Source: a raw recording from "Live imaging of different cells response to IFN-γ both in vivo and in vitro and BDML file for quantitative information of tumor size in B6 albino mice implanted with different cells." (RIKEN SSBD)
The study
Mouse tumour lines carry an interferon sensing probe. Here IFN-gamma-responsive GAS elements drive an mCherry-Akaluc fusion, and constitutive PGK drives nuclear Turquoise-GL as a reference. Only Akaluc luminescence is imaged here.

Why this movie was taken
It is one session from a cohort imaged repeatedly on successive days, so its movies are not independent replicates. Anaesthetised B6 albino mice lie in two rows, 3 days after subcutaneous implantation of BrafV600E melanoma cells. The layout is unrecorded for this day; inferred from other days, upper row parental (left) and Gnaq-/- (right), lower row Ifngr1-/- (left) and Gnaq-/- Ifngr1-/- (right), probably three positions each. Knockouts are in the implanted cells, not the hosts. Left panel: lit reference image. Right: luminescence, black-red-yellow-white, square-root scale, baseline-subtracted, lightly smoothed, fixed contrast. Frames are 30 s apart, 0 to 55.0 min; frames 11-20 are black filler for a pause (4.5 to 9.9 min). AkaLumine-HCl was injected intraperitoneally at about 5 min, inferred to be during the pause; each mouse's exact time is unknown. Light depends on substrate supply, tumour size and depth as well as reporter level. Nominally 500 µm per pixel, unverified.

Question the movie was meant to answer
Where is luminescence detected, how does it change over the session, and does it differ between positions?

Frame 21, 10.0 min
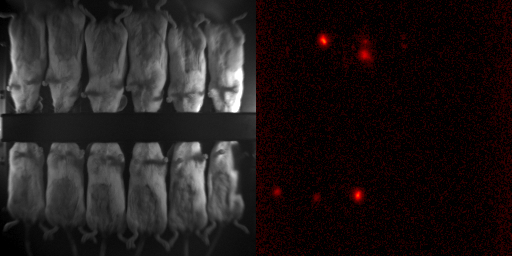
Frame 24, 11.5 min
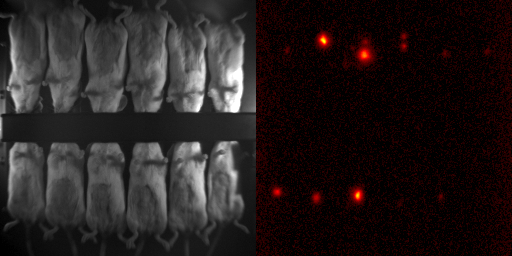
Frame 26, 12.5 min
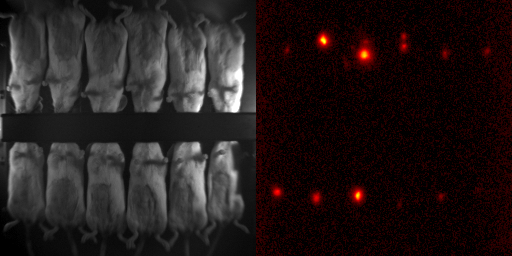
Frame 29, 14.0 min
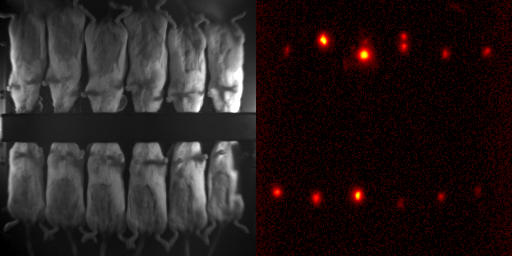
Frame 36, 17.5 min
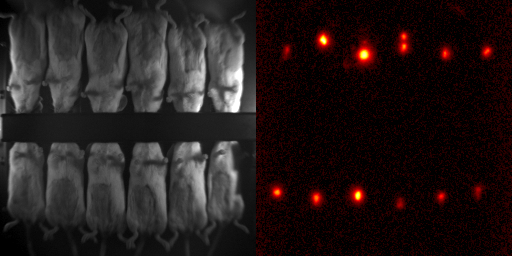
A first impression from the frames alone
Tumour implants presumed to lack the IFN-γ receptor still emit strong Akaluc light. Seen: the first three lower implants are lit by 10.0 min and stay bright. At peak the third lower is over three times the first upper (measured in the notes). Established: cells without IFNGR1 cannot activate STAT1 through IFN-γ, but type I interferon also activates STAT1 and can weakly engage GAS elements. Inference: much of the day-3 signal may be promoter leak or IFN-γ-independent STAT1 activity, such as a response to implantation injury. Parental brightness could not then be read as IFN-γ sensing. The layout is inferred and there is no cell-number reference.

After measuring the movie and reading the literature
Receptor-less tumours glow like normal ones early
Three days after implantation, 6 of 6 mouse tumours presumed unable to sense interferon-gamma glowed within the brightness range of presumed normal ones, so early brightness alone cannot be read as interferon-gamma sensing; the cause was not tested, and the source paper already reports no significant difference between them at day 7.

The tests that would decide the cause cannot be run here: no mutated-GAS reporter, cytokine blockade, Ifng-/- host, genotype check or constitutive reference accompanies these movies. What follows separates what is seen from what is inferred.

Seen: the implants presumed to lack IFNGR1 light up. 3 of 3 exceed pre-injection noise at frame 21 and stay fixed to frame 111. The third lower mouse peaks at 3.06 times the first upper, but that comparator is the dimmest and slowest of its trio. By group the two are alike: ratio 1.02 in May, and 1.03 (day 2) and 0.93 (day 3) in July. Across both day-3 cohorts 6 of 6 lower-left mice exceed the dimmest upper-left one, yet only 1 of 6 exceeds its cohort's upper-left median, and 7 of 18 pairings favour the knockout. So they are comparable, not brighter. The pooled ratio, 0.97, has an interval of 0.57 to 1.66, which leaves room for modest IFN-γ effects. Box size and choice of measure do not change this.

Against my reading: 6 of 6 double knockouts, equally receptor-null, are dimmer than every Ifngr1-/- mouse at day 3, by 3.4 times in May and 18.8 in July. A uniform leak fails. Later ratios fall (0.26, 0.08, 0.47), but not significantly in any one movie (p 0.20 to 0.30), and 0.055 for the day-7 pair. On May day 4 the Gnaq-/- trio also dropped against parental (0.99 to 0.35), so IFN-γ sensing is not the only way to read that step. Two May mice were still rising when recording ended.

Inferred: I favour basal promoter output multiplied by cell number in a bright clone, with other STAT-activating cytokines secondary. Injury or type I interferon is possible (type I interferon can work through GAS) but nothing here tests it. The practical half of the first reader's view survives: early parental brightness alone is not a measure of IFN-γ sensing. This is claimed only for these BrafV600E implants in two cohorts, with sides of the layout inferred.

Known: the source paper, PMC10511040, reports that parental bioluminescence was higher than Ifngr1-/- but not significantly at day 7, with days 3 to 7 in Fig. 4A by the caption. It proposes other cytokines for residual activity, and turns to the mCherry/Turquoise-GL ratio because total light depends on cell number, depth and injection. I could not view the figure. Explicit early parity is the only part the text does not spell out. The finding is real and ordinary.

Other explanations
1. IFN-γ-independent STAT activation in vivo (type I IFN or other cytokines), about 20% as main cause; untested. For: the authors invoke other cytokines for Ifngr1-/- versus double-knockout GAS activity in flow cytometry; a review says IFN-I-induced STAT1 homodimers act on GAS, less potently. Against: the authors call it not dominant; the double knockout should keep type I receptors yet is dim. Injury response: no evidence either way.
2. Clone or cell-number differences alone, with little basal leak per cell needing explanation, about 20%. For: single-cell clones, no reference channel. Against: Turquoise-GL was normalised by sorting before injection; whether it held in vivo at day 3 is unknown, and the paper reports reduced Turquoise-GL in the double knockout at day 7, which could itself help make that control dim.
3. Wrong layout, about 5%. Against: the May day-3 pattern (double spot at upper 4, very bright upper 3, dim lower-right trio) recurs on May day 4, and July, with a file note, has the same lower-left bright / lower-right dim order. Left/right sides remain inferred.
4. Optical or display artefact, under 1%. Against: dark before injection, discrete fixed spots, empty region unchanged (0.31 versus 0.33).

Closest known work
PMC10511040 (opened; source paper): same reporter, tumours and comparison; non-significant parental versus Ifngr1-/- bioluminescence at day 7, other-cytokine activation proposed, ratiometric readout recommended. Left as possibly new: only an explicit statement of parity at days 2-3, which its Fig. 4A may already show for day 3.
PMC5985295 (opened in passages): review; type I IFN activates STAT1 homodimers on GAS, less potently, and unphosphorylated STAT complexes are linked to IFN-independent basal expression of some genes. Mechanism only.
PMC7305033 (tried, not in the open collection): content not checked.

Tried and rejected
Projection/display: totals come from an inverted 8-bit, smoothed, baseline-subtracted rendering of a 2D surface image, not raw counts. Three box widths and four measures leave the day-3 ratios near 1 (May 0.98-1.19, July 0.92-0.99), so this processing is unlikely to create parity. At most 5-14 clipped pixels per frame slightly understate the brightest mice, mostly upper-left ones late on, so late ratios may be slightly too high. Depth and surface projection cannot be corrected. Movies are not on one scale, so only within-movie ratios are used.
Rejected: early-frame comparison (substrate arrival differs per mouse); the single-pair threefold figure as a group statement; my earlier firm wording that equality is lost later. July day 7 upper fourth position is empty, so its upper-right group ratio is unused. Searches for receptor-null GAS-reporter signal found nothing closer.

